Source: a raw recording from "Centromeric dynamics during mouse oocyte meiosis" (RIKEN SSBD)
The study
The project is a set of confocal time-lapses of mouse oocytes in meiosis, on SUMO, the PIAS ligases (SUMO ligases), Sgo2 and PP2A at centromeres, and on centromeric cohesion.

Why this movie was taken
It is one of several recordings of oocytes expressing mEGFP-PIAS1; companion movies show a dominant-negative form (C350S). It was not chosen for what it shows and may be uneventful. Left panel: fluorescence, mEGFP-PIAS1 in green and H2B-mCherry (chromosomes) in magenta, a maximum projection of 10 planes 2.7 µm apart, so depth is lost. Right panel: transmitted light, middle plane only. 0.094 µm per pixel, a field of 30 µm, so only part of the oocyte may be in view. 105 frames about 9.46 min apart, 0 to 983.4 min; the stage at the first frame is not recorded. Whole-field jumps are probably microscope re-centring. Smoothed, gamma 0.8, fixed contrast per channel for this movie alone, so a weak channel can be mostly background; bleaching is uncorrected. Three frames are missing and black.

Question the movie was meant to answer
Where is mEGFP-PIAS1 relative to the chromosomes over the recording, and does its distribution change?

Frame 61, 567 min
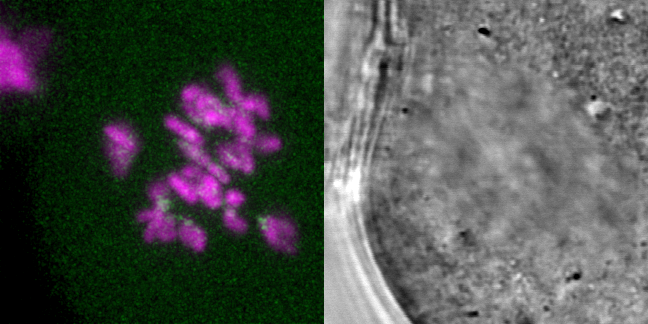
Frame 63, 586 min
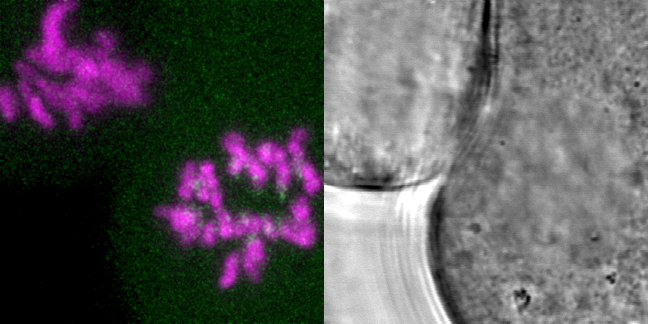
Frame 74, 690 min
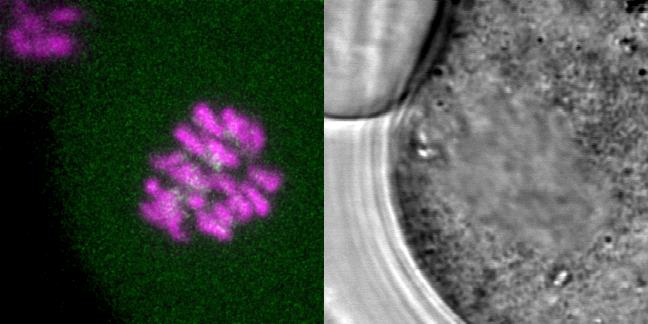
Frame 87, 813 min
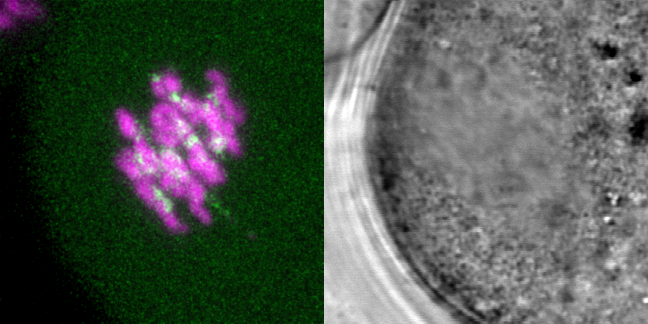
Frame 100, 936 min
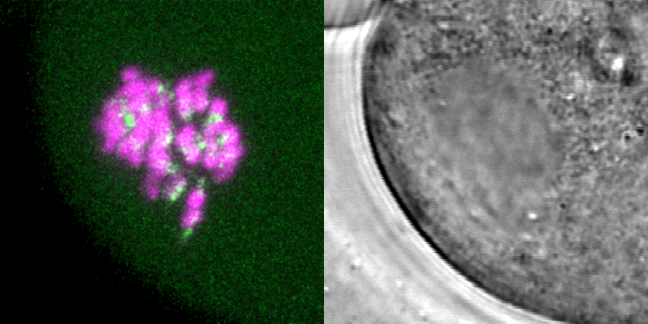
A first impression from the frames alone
MEGFP-PIAS1 loads in two waves: bright patches after anaphase I, partial release, then compact foci in prolonged meiosis II. Seen: the coat is even at 511 min. Patches appear within one interval at 520 min, peak at 530-539 min, and are hard to see by 605-652 min. Compact foci then build from about 738 min. The diffuse cytoplasmic PIAS1 does not fall while the first patches fade, so recruitment does not simply follow PIAS1 concentration. H2B-bright chromosomes without patches argue against bleed-through, and bleaching cannot explain either gain. Inference: the first wave starts about 55-75 min after anaphase, when mouse oocytes are known to pass from low to rising CDK1 activity without a nucleus. Binding may therefore follow a short phosphorylation or SUMO-substrate window, and the second wave may reflect slow accumulation of substrate or of PIAS1 itself. Companion oocytes reportedly gained late foci with bivalents still joined, so the late wave may depend on time or dose while the first depends on exit from meiosis I.

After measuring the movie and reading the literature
PIAS1 marks oocyte chromosomes twice around meiosis
In 2 of 2 recorded mouse oocytes that divided while expressing active GFP-tagged PIAS1, this SUMO-attaching enzyme gathered in bright spots on the retained chromosomes within about an hour or so of the first meiotic division, partly faded over the next one to two hours and brightened again later, while 2 of 2 oocytes that did not divide gained spots too but without a comparably deep fade.

Untested first: there is no centromere marker, CDK1 or SUMO readout, dose series, endogenous PIAS1 or single z-plane, so cause and exact site remain inference.

After the first meiotic division a mouse oocyte must keep sister chromatids together for hours, and PIAS1, a SUMO ligase, belongs to a family implicated in this. The first reader saw GFP-PIAS1 load twice. The pixels confirm it in 2 of 2 dividing oocytes with active PIAS1. In L12, homologs separate at about 454-463 min; spots jump from 3 to 12 in one interval at 520 min, peak by 548-558 min (21-23), fall to 5-13 by 595-671 min and return to 24-30. Green divided by H2B goes 0.14, 0.28, 0.15, 0.32 while cytoplasm rises slightly. In L2 the same ratio goes 0.41, 0.12, 0.20 after division; its onset was out of field.

Several results narrow the claim. Release is partial: integrated signal in L12 falls only about 31%, and early spreading contributes. The 2 of 2 non-dividing oocytes also gain spots, L1 over 40-60 min at nearly the same clock time as L12, so exit from meiosis I is not needed for spots. Nor are they free of decline: L1 dips by 22% and recovers, and both drift down late; the dividing oocytes dip by 46% and 72%. What tracks division is the depth of the trough, in two against two oocytes. C350S shows no spots in 2 of 2 movies, but lower cytoplasmic dose is possible and its late stage after division was not in view.

Could the projection do it? A maximum projection with 2.7 µm steps can miss or merge spots, and a session-wide drop occurs near 800 min. Neither readily explains troughs of about ten frames at different clock times in L12 and L2 that survive division by H2B. Absolute amounts are not reliable. Spot counts, 32-44 on bivalents and mostly 21-28 on dyads, loosely suggest centromere regions.

The probable source, Ding et al. 2018, was not openable. PMC12436617, the nearest paper opened, says from it that PIAS is required for pericentromeric cohesin after anaphase I. The first wave is therefore very probably known. The partial fade and reload were not found in the open papers searched; the reload may simply be accumulation of the expressed protein. In worm oocytes the relative GEI-17 leaves in anaphase, the opposite phase. The interpretation is partly supported: a repeatable pattern in two overexpressing oocytes, with mechanism open. Single-plane imaging with a centromere marker and CDK1 sensor at several doses, and staining of endogenous PIAS1 at 60 and 180 min after anaphase, would decide.

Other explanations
(1) Dose or time threshold for overexpressed PIAS1, with the fade coming from chromosome spreading. For: cytoplasm rises throughout; L1 and L7 gain foci undivided; integrated loss in L12 only about 31%; L1 also dips by 22%. Against: cytoplasm does not fall in the dip; green/H2B falls 46% and 72%. About 30% as sole account; likely for the late wave. (2) Focus, projection or acquisition fluctuation. A drop near 800 min shared by L12, L7 and L1 shows session-wide fluctuation exists. Against for the main trough: it falls at different clock times (L12 about 605-660, L2 about 690-800 min), lasts about 10 frames and survives division by H2B. About 7%. (3) Bleed-through or bleaching. Against: H2B-bright C350S chromosomes have no foci; bleaching gives no gain. About 2%. (4) C350S negative is due to low dose or scaling. Contrast there is set by very bright nuclear GFP; chromosome/local cytoplasm is 0.8-1.2 in L21, and its detector threshold is higher (sd 5 against 3.3), although the same sd in L7 detected 30-42 foci. Not excluded. (5) Condensates not at centromeres, including imaging damage: about 20%, no marker.

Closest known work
Ding 2018 (no PMC id, not opened): probably the same post-anaphase enrichment; fade and reload unchecked. Nearest opened: PMC12436617 (passages) says PIAS/SUMO is needed after anaphase I; no PIAS1 time course in the passages read. Left as possibly new: the partial fade and later reload. PMC8206635 (opened by passages): SUMO2 and SUMO3 at the centromeric region in MI and MII mouse oocytes; fixed stages, not PIAS1 kinetics. PMC6138424 (opened by passages): worm oocytes, the PIAS GEI-17 leaves ring complexes from early anaphase and ring complexes are also present in meiosis II; opposite phase. PMC5222697 and PMC6679583 (not opened): worm SUMO/GEI-17. PMC8445599 (not opened): transient SUMO-2 on RepoMan in late telophase, somatic cells. PMC9194678 (opened by passages): SUMO at pericentromeric heterochromatin of maturing oocytes; no live PIAS1 in the passages read. PMC8629431, PMC8013787 (opened by passages): cohesin protection; no PIAS passages returned.

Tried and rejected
Compaction, bleed-through and bleaching as sole causes. L2 frames 60-64 dropped for the retained set because the mask follows the polar body, so wave-one onset is timed in L12 only. Polar-body exclusion dropped as a claim. L1 foci after frame 63 were not counted; its later course rests on intensity only. In L21 frames 58-61, which chromosome set is in view is not certain. Bright ring between oocyte and polar body in L2 frames 60-66, probably midbody, and late green threads beyond H2B (L12, L1) are separate features, not pursued.

